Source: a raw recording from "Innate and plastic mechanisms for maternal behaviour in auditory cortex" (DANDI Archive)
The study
The authors imaged calcium in excitatory or inhibitory neurons of the auditory cortex of female mice (mothers, and virgins before or during co-housing with a mother and litter) while playing pure tones, recorded pup distress calls, and calls morphed to be faster or slower. They ask how much cortical sensitivity to pup calls is innate and how pup experience and oxytocin shape it.

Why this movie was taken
NV32, a C57BL/6 virgin female, was co-housed, tested for retrieval every 12 h and imaged at several stages; this is the stage when she had just begun to retrieve pups. Prototypical calls (with the most common interval between syllables) were played; sound times are not stored. In vivo two-photon imaging of a calcium indicator (type not recorded) in excitatory neurons; brighter means more calcium, which rises with firing. One grey panel, 3.9 frames/s, 0 to 58.62 s, cut from raw frames 506-739 of 1220. A 5-frame (1.3 s) running mean and 1.1 px smoothing blur brief events; fine flickering grain is photon noise. Motion and bleaching are uncorrected; contrast is fixed; scale and orientation are unknown.

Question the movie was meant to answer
Do excitatory neurons in this field change in brightness while prototypical pup calls are played, and if so which ones and when?

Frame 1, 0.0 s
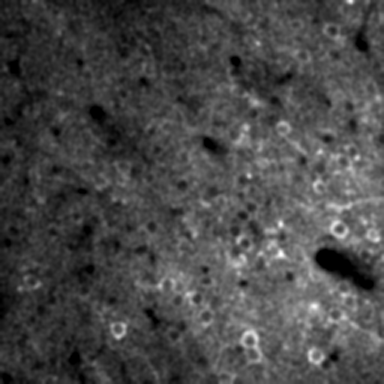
Excitatory neurons of the auditory cortex are seen here in optical section, in a virgin female who has just begun to retrieve pups. They carry a calcium indicator: spikes open voltage-gated calcium channels, calcium enters, and fluorescence rises quickly, then decays over roughly a second as calcium is pumped out. The indicator stays in the cytoplasm, so the best-labelled somata appear as rings around dark nuclei, several of them near the large vessel. A few thin processes, probably dendrites, run between them. The diffuse glow is neuropil, the mesh of dendrites and axons whose pooled signal can also follow network input. Blood vessels carry no indicator and appear as dark gaps; the smaller dark discs are probably unlabelled cells, nuclei of weakly labelled ones, or capillaries in cross-section.

Prototypical pup calls should reach these neurons through the auditory thalamus and local circuits, and the experiment asks which cells respond. In other work, such responses are often sparse, with inhibition limiting firing.

For now the field looks like a baseline, with many faint cells and a few bright rings. One frame cannot separate recent firing from strong indicator expression, and the brighter neuropil around the large vessel may reflect uneven expression or illumination. Only changes over time can identify responders.

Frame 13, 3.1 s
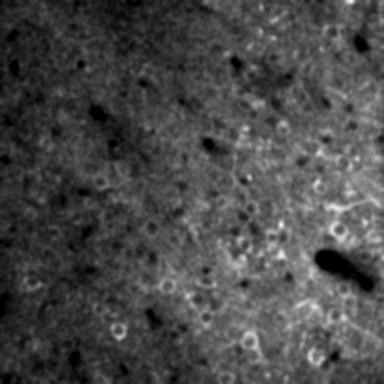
One neuron probably fires a short burst: an angular cell body with a long process, lying just beyond the ring-shaped neuron at the large vessel. Its soma and process brighten together between 0.5 and 1.0 s, stay high to about 1.8 s, and have largely dimmed by 3.1 s. This fast rise and slower fall fits calcium entering with spikes and then being cleared. The process is probably a dendrite, where backpropagating spikes would also open calcium channels. The large-vessel ring beside it and other rings hold steady during the rise, so this is not a field-wide change.

Several compact spots also brighten around 1.5 to 2.3 s and then fade. Two lie beyond this neuron; two others, one to the upper right of the large-vessel ring and one below the vessel, rise together. They may be other active cells or processes.

By 3.1 s a dendrite has faded while other fibres appear across the right half. That pattern suggests the brain moved slightly in depth, not that many cells changed activity, and the shift may also contribute to the late dimming. Without sound times, the burst could be call-evoked or spontaneous.

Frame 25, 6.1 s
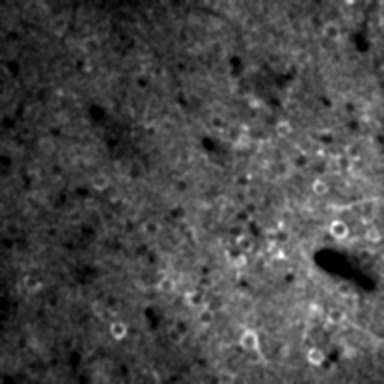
At least one new neuron probably fires here: the ring-shaped cell to the upper right of the large-vessel ring, beyond a steadier ring. Its soma brightens sharply between 4.1 and 4.6 s, peaks near 5.1 s and is nearly back to baseline by 6.1 s, while that neighbouring ring changes little. A rise confined to one cell, then a fall within about a second, fits a short burst followed by calcium clearance.

A second candidate, a filled, angular soma near the bottom right, appears from about 3.1 s, is brightest near 4.4 s and fades to a haze, but shifting depth could contribute.

Most fibres that emerged near 3.1 s fade by about 5.1 s, supporting a transient depth shift. One of them, a vertical dendrite descending from a cell beside the small central vessel, brightens with that cell near 4 s, so it may be active as well.

The large-vessel ring brightens from 4.9 to 5.9 s, then returns to its starting level. It rises above its equally sharp state at 0 s, so modest firing is plausible, with refocusing contributing. The process-bearing neuron beside it, a different cell, does not join in. Activity looks sparse and staggered; whether calls drove it is unknown.

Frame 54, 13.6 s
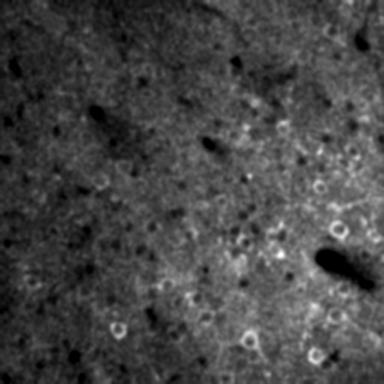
Several processes and compact structures probably undergo strong calcium transients here, while the well-labelled cell bodies stay nearly steady. By 7.4 s, one intense spot appears to the upper right of the large-vessel ring, others appear below the vessel, and short fibres light up in the far upper field. The spots are much weaker by 8.7 s and gone by 9.7 s, consistent with calcium clearance. They are filled and smaller than the ring-shaped somata, so they may be thick dendrites cut in cross-section, whose cell bodies lie at another depth. The spots on the two sides of the vessel also rose together, more weakly, near 2 s, which suggests common input, one shared parent cell or synchronous firing.

At 9.7 s, the angular cell beside the small central vessel brightens with its thin descending dendrite and branches, the same one seen near 4 s, and the dendrite is mostly lost by 11.0 s. Soma and dendrite rising together fit a burst. Neighbouring rings stay sharp during both episodes, so a depth shift alone is less likely, and this dendrite was probably partly active near 4 s too.

By 13.6 s the field is close to baseline. Whether calls triggered either episode remains unknown.

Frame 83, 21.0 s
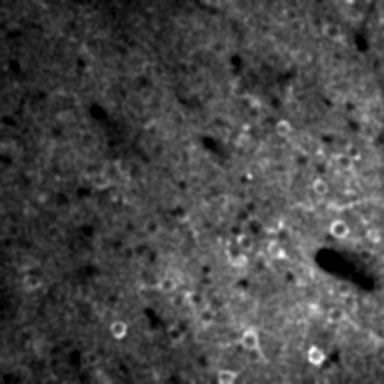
The same group of compact structures around the large vessel probably becomes active again. By 14.8 s, intense filled spots reappear to the upper right of the large-vessel ring and below the vessel, with smaller ones nearby, much as at 7.4 s. The flanking pair rises together and falls almost together, mostly gone by 16.4 s, with the upper-right one trailing by a fraction of a second, perhaps from a larger calcium load or later spikes. Neighbouring rings stay steady, so movement is unlikely. A repeat with similar membership strengthens the case for shared input, local coupling or a common parent cell. Recurrence after about 7.5 s could reflect repeated calls, but spontaneous synchrony would look similar without sound times.

A quiet stretch follows. Then, from about 20.5 to 21.0 s, two somata brighten: the ring near the lower right and a previously faint cell at the bottom edge, whose short processes also emerge. The ring cell between them in the lower field changes little and the section is very stable here, so firing is more likely than a depth shift in both.

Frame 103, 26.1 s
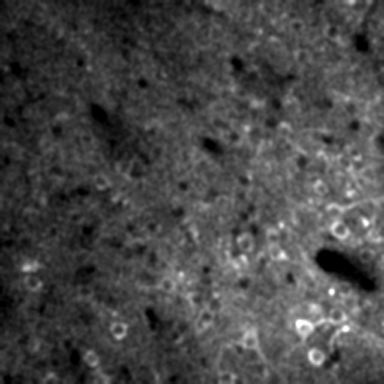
The ring-shaped neuron at the lower right probably keeps firing, in two steps: it reaches a plateau near 21.5 s, climbs again to a peak near 23.0 s, then slowly fades to a thinner ring. A rise lasting over two seconds suggests repeated spikes outpacing calcium clearance. Its bottom-edge companion follows a similar course, with one peak near 21.5 s and a larger one near 23.5 s before dimming, so the two may share input.

As they fade, another soma at the bottom edge, farther left, brightens to a peak near 24.1 s and declines, and a compact structure above the process-bearing neuron, where a spot also lit near 2 s, peaks around 24.5 s. Next, a previously invisible soma just above the lower-right ring emerges by 25.3 s and is brighter at 26.1 s, alongside an arching process and a separate curved one with a bright spot. By 26.1 s, spots also appear below the large vessel and to the upper right of its ring, where the earlier group was active, so the group is probably re-engaged, but after a longer gap than before.

Some rings, including the small one in the upper right, blur as other cells appear toward the lower left, so a depth shift probably contributes. The strong soma rise still favours firing.

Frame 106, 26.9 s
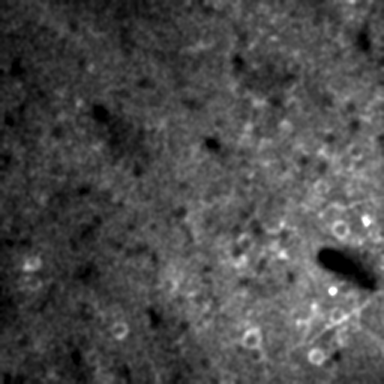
The compact structures flanking the large vessel probably load with calcium again while the imaged plane shifts in depth. The one below the vessel and the one beyond its ring neuron rise in step from 26.1 s and by 26.9 s stand almost as high as at 7.4 s. Those earlier flares occurred with the section steady, so a third joint rise to a similar level is unlikely to be refocusing alone, and shared input or a common parent cell remains a good explanation.

Elsewhere the section does change. The bright soma above the lower-right ring stays strong until 26.4 s, then is largely lost by 26.9 s along with its arching process, while a straight oblique dendrite emerges across the same region. Calcium clearance could dim the soma, but would not by itself reveal a different process. The branching neuron in the lower field also shows a clearer ring and dark nucleus, and several lower-left cells blur. The lost soma had outshone the resting rings around it, which a brief burst explains more easily than focus alone, but its appearance and loss so close to the shift leave both possible. No call response can be assigned.

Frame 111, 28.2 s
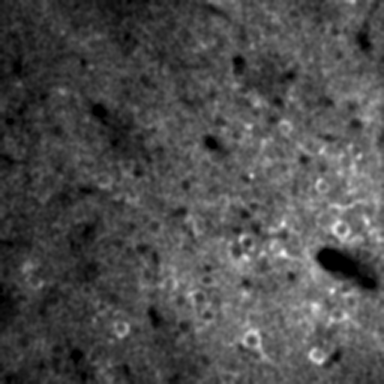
The pair of compact structures beside the large vessel probably clears its calcium as the imaged plane settles. Both stay intense until 27.4 s and weaken together to faint remnants by 28.2 s, much as they did after 7.4 and 14.8 s, when the section was steady. Leaving focus may contribute here, and frame averaging smooths the slope, but the parallel fall again fits a shared source.

Most other fading cannot be read simply as neurons falling silent. The oblique dendrite fades first, largely gone by 27.6 s, and uncovers a ring-shaped soma in its place. The small upper-right ring, blurred since about 26 s, regains its dark nucleus along with cells left of the large vessel, while the pair at the far lower left dims mainly after 27.6 s. Such mixed gains and losses fit movement better than a network-wide drop in firing.

In the upper field, one of the short fibres seen near 7 s brightens again around 27.4 s and is gone by 28.2 s, perhaps a dendrite or axon active a second time. The large-vessel ring looks slightly brighter, probably from focus. No somatic burst is clear and no call response can be assigned.

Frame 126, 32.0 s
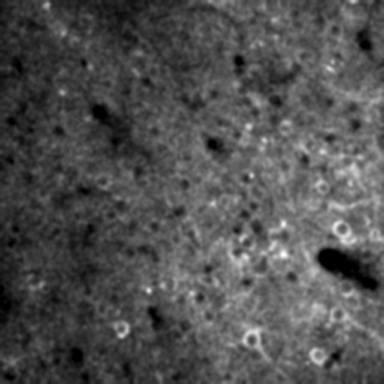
Compact structures in the upper-left field probably undergo strong calcium transients, the strongest activity there so far. Between 28.7 and 29.4 s an intense filled spot appears beside the upper-left vessel, with weaker ones to its left and near the top left corner, and a small pair between that vessel and the central one. The vessel-side spot fades from 30.2 s and is faint by 31.2 s, while one at the top edge peaks near 31.0 s and drops by 32.0 s. Ring-shaped somata in the lower field stay sharp throughout, so calcium entry into dendrites cut in cross-section is more likely than a large depth shift. The section does sit slightly displaced sideways from its starting place, which may have brought some of these structures into view.

The structure beyond the large-vessel ring flares again by 30.2 s, stays bright to 31.2 s and is lost by 32.0 s. Its partner below the vessel rises and falls at the same time, though to only about half its earlier height, while the third, lower spot barely responds. The pair therefore still acts together, with varying strength and membership around it. This flare comes under four seconds after the last, which weakens my earlier suggestion of a roughly 7 s call-locked rhythm. A long oblique dendrite at the lower right also emerges, but slight refocusing could expose it.

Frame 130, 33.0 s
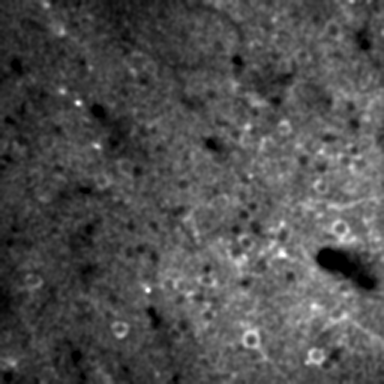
The imaged plane probably drifts slightly, so much of the change here is a different slice through the network rather than new firing. A thin, curved dark line, probably an indicator-free capillary, sharpens in the upper field, and calcium dynamics cannot produce that. Over the same second, the soma below the large vessel loses its clear ring while the dendrite beside it shows a second branch, the ring at the vessel's lower edge fades, and a far-left soma and one left of the vessel gain clearer rings. The large-vessel ring and the branching neuron stay in view, so the shift is small.

Three compact spots are the best candidates for activity. Two lie beside the upper-left vessel: the nearer is clear by 32.5 s, the one below it by 32.8 s, and both persist at 33.0 s. A third, beside the lower-left vessel, is bright from about 32.0 s and peaks near 32.8 s. They could be dendrites loading with calcium, but refocusing could also expose them. The bright pair in the upper right fades meanwhile. No soma shows a convincing burst, so no call response can be assigned.

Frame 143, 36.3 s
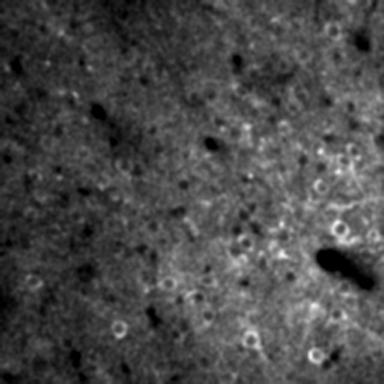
The ring-shaped neuron just above the small upper-right ring probably fires a burst. It is the same cell that burst near 5 s, now with a dendrite in view. That descending dendrite is faintly visible by 34.0 s. By 34.8 s the dendrite, the soma and a compact spot against it are bright; the spot dims first, while the soma stands out as a ring at 35.3 s, and all have weakened by 36.3 s. Shared brightening of soma and dendrite fits spikes propagating back and opening calcium channels, and the small ring and the large-vessel ring hold steady. A second rise in one cell makes it a better candidate than any seen only once, though the 30 s gap is no guide to a call.

The upper-left spots beside the vessel fade by 34.0 s while the dark capillary remains sharp, which favours calcium clearance over refocusing. A structure near the top left corner peaks at about 34.2 s and has lost more than half its signal by 35.3 s, and the spot beside the lower-left vessel relights near 35.5 s, so activity there is staggered.

Later the capillary blurs and the soma below the large vessel regains its nucleus, so the plane probably drifts back. This may shape the burst's decay, and its link to calls remains unknown.

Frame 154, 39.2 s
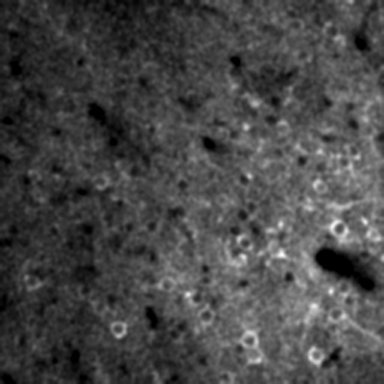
The imaged plane probably returns toward its usual place while a new neuron begins to brighten. A ring-shaped soma just below the branching neuron gains signal from 38.7 s and is clear by 39.2 s, brightest along its lower edge, while the branching neuron's ring is unchanged and its descending dendrite becomes hard to follow beside the brighter cell. Landmarks across the field match the early frames well at this point, so the rise may be the onset of firing; the small drift could still contribute. A curved process in mid-field fades after 37.4 s, and the dark capillary at the top sharpens again, which are better explained by focus.

The neuron that burst above the small upper-right ring keeps some signal in its soma and dendrite until about 37.4 s, then fades, fitting a few later spikes followed by clearance.

A compact spot below the large vessel is clear by 37.9 s, and the one beyond the large-vessel ring by 38.7 s. Both crest together near 38.8 s, well below their earlier flares, so the pair is probably mildly active. The large-vessel ring stays steady. No call response can be assigned.

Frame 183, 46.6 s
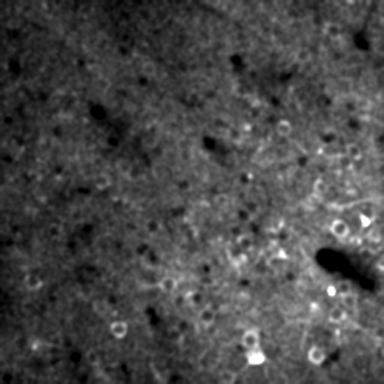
The excitatory neuron just below the branching neuron probably fires repeatedly, giving the strongest somatic signal so far. Its soma dims briefly at 40.2 s, climbs steeply to fill the cell by 41.0 s and stays intense to 46.6 s. The signal reaches the top of the display range, so its true peak is hidden, but the bright area swells near 41.5 and 44.0 s with dips near 42.3 and 45.3 s, as expected if several bursts keep admitting calcium faster than it is cleared. The branching neuron's ring beside it and most landmarks stay nearly steady, so refocusing is unlikely, and the brightening at 39.2 s was probably the start of firing.

Other activity overlaps with it. The compact structure near the small upper-right ring, active earlier near 24 s, is bright from 41.7 to 45 s and then fades. A spot beside the upper-left vessel shows at 42 to 43 s. The dendrite descending from the cell beside the central vessel, last seen near 9.7 s, reappears at 43 to 44 s.

By 46.6 s the pair flanking the large vessel flares together again, strengthening the case for shared input or a common parent cell. Any link to calls remains unknown.

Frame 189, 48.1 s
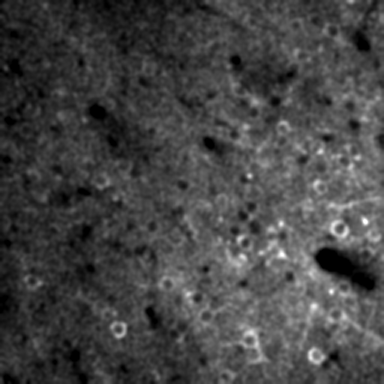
The neuron below the branching cell probably stops firing and clears its calcium. Its soma dims steeply from 46.6 to 47.4 s, losing about half its excess signal in under a second, and by 48.1 s only a faint outline remains with the branching neuron's descending dendrite running past it. The dendrite need not have moved into view: it was visible before the cell lit up, and a bright soma would mask it. The oblique dendrite at the lower right, a ring at the bottom edge and one near the top right grow a little clearer, so slight refocusing may add to the change, but the branching neuron's ring and the other landmarks hold their places throughout. Firing followed by calcium clearance is therefore the better account of the long somatic signal.

The pair flanking the large vessel fades in parallel, stepwise after about 47.1 s, leaving only small cores at 48.1 s. The large-vessel ring stays bright between them, so shared calcium clearance is likely. Synchronous decline again fits common input, but no call link can be assigned.

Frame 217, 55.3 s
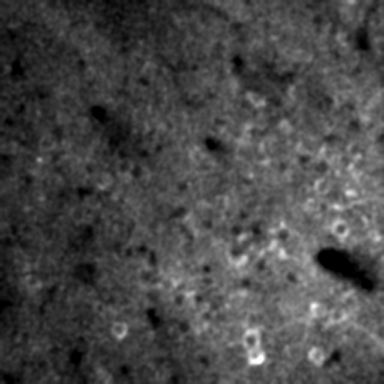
The neuron below the branching cell probably fires twice more. It brightens modestly from 49.2 s to a peak near 50.4 s, is back to baseline by 51.7 s, when the branching neuron's dendrite is easily seen past it, then rises again from 53.8 s and is intense by 54.8 s. Landmarks are at their steadiest from 49 to 53.8 s, so the smaller rise and fall fit a short burst and calcium clearance rather than movement. The larger rise also starts before the field shifts. By 55.3 s a depth shift is evident: the small upper-right ring and several somata blur, and the large-vessel ring dims, so the end of this burst is harder to read.

The pair flanking the vessel has largely faded by 49.4 s while rings stay sharp, which favours calcium clearance. The compact structure right of the small upper-right ring, already active near 24 and 43 s, brightens slightly near 49.4 s, then strongly from 53.8 s with a peak near 54.5 s, so it again overlaps with the firing neuron. The branches of the central-vessel dendrite show clearly from about 53 to 54.0 s, probably another transient in that tree. No call link can be assigned.

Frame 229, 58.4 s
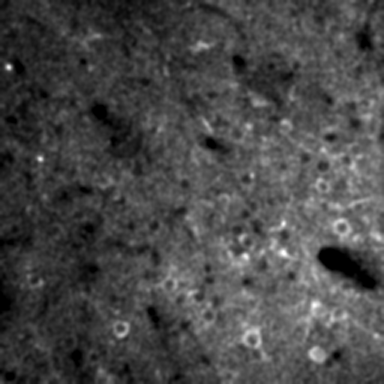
The neuron below the branching cell probably clears its calcium while the imaged plane is still moving: its soma dims by 55.8 s, is nearly gone by 56.8 s, and the branching neuron's descending dendrite stands clear by 57.3 s. The fall takes about as long as the one after 46.6 s, when the section was steady, so movement is not needed to explain it. Movement does explain other changes. The small upper-right ring regains its nucleus from 55.8 s. The oblique dendrite seen during the shift near 27 s shows best around 56.3 s, then a ring-shaped soma replaces it. The lower-right ring neuron becomes a filled disc by 57.9 s, probably because the section now grazes its soma above or below the nucleus.

Several compact structures are probably active. The one beyond the large-vessel ring has a small peak near 55.8 s and fades by 57.3 s, without a clear rise in its partner; the one right of the small ring rises again to about 57.5 s, then fades while neighbouring rings stay sharp, fitting calcium clearance. A far-left spot brightens, vanishes and returns, and another at the upper-left edge lights up at 57.3 s; both may be dendrites in cross-section. Processes emerging in the upper field by 58.4 s could be active or refocused. No call response can be assigned.

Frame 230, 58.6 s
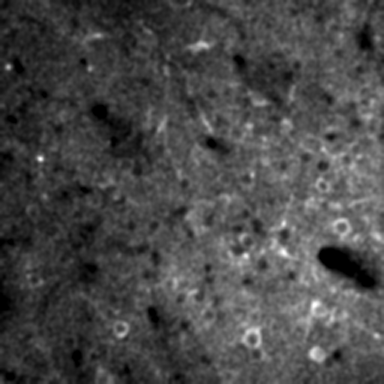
Thin processes in the upper field continue to brighten, probably because calcium rises in them together. A short oblique process left of the small central vessel becomes distinct, a faint vertical fibre appears beside it, and the process just above that vessel and the short fibres farther up stand out. Several of these are the same fibres that lit together near 7 s, when the section was steady, and other shifts of the plane did not bring the whole set out. Recurrence as a set fits branches of one neuron or co-active axons and dendrites. The plane is still moving here, since a soma left of the branching neuron loses its clear nucleus and the one below the large vessel changes outline, so refocusing may add to the effect. The large-vessel ring, the small upper-right ring and the branching neuron hold steady, so no burst is evident there.

The movie therefore ends with individual neurons and compact structures as candidate responders, their activity mostly sparse and staggered, apart from sets that recur together: the structures beside the large vessel and, probably, these upper fibres. Because sound times are missing, and depth shifts cloud some changes, none can be assigned to the pup calls.

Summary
Excitatory neurons report spiking through calcium entry, which brightens the cytoplasmic indicator within a few frames and then fades as calcium is cleared. Most ring-shaped somata stayed near baseline, with brief, staggered rises in a few cells. An angular neuron with a long process, beside the large-vessel ring, probably fired at 0.5-2 s; the ring above the small upper-right ring fired twice, near 5 and 35 s; a cell and its dendrite beside the central vessel lit near 4, 9.7, 43.5 and 53.5 s; the lower-right neuron and a bottom-edge cell rose in two steps at 21-24 s. Compact structures on both sides of the large vessel flared together at about 7.4, 14.9, 27, 30.7 and 46.8 s, and weakly near 2 and 38.8 s.

The neuron below the branching cell gave the strongest somatic signal: onset at 38.7 s, intense from 41 to 46.6 s, then further bursts near 50.4 and 54.9 s. Landmarks stayed steady through most of this, so real firing is much likelier than the drift I first considered. Depth shifts near 3-4, 26-33 and 54-58.6 s confound other changes.

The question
Partly. Some excitatory neurons do change brightness, but the movie cannot show that calls drive them. The best somatic candidates are the neuron below the branching cell, the lower-right neuron, the process-bearing neuron early on, and the upper-right ring that burst twice. The large-vessel ring rose only modestly near 5.4 s. The pair beside the large vessel carries real calcium signals, because it flared repeatedly while landmarks held still, though its cells are unidentified. Its intervals ranged from under 4 to 12 s, which does not suggest a fixed call rhythm. Isolated somata and processes that appeared only near 26-28 s or after 55 s are less safe because the plane moved. Without sound times, evoked and spontaneous activity look alike, and steady cells cannot be called unresponsive. Sparse activity is itself expected: in awake rat auditory cortex, sounds typically drive high firing in under 5% of neurons at any instant (PMC2214813).

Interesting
1. The two main structures flanking the large vessel followed each other closely throughout (correlation 0.91; at most 0.44 when one trace was shifted in time). The same pair also flared together in another recording of this field during pup calls. They could be branches of one neuron, since calcium events in apical tufts are often widespread and highly correlated (PMC6974354, visual cortex), or separate cells sharing input. I am confident of the co-activity, but not of its cause. Volumetric imaging and tracing, with correlations measured in silence and during calls, would separate these.

2. Two touching neurons behaved differently: the lower one was intense for about six seconds and burst twice more, while the branching cell barely changed. This could mean different inputs, inhibition or excitability within a very small neighbourhood. I am confident of the contrast, though the display ceiling hides the true height of the signal. Motion-corrected repeats with sound times, plus paired recordings, would test it.

3. The tissue shifted sideways slightly as well as in depth: landmarks at 32.0 and 58.6 s sit displaced from those at 0.0 and 46.6 s. Nearly all the upper-left compact structures flared during these displaced periods, so either movement brought them into view or the same state made them active. The animal's movement or arousal may cause the shift, and both can change cortical firing. I am confident of the shift, but its cause is a guess. Tracking vessels alongside face, pupil and running would test it.

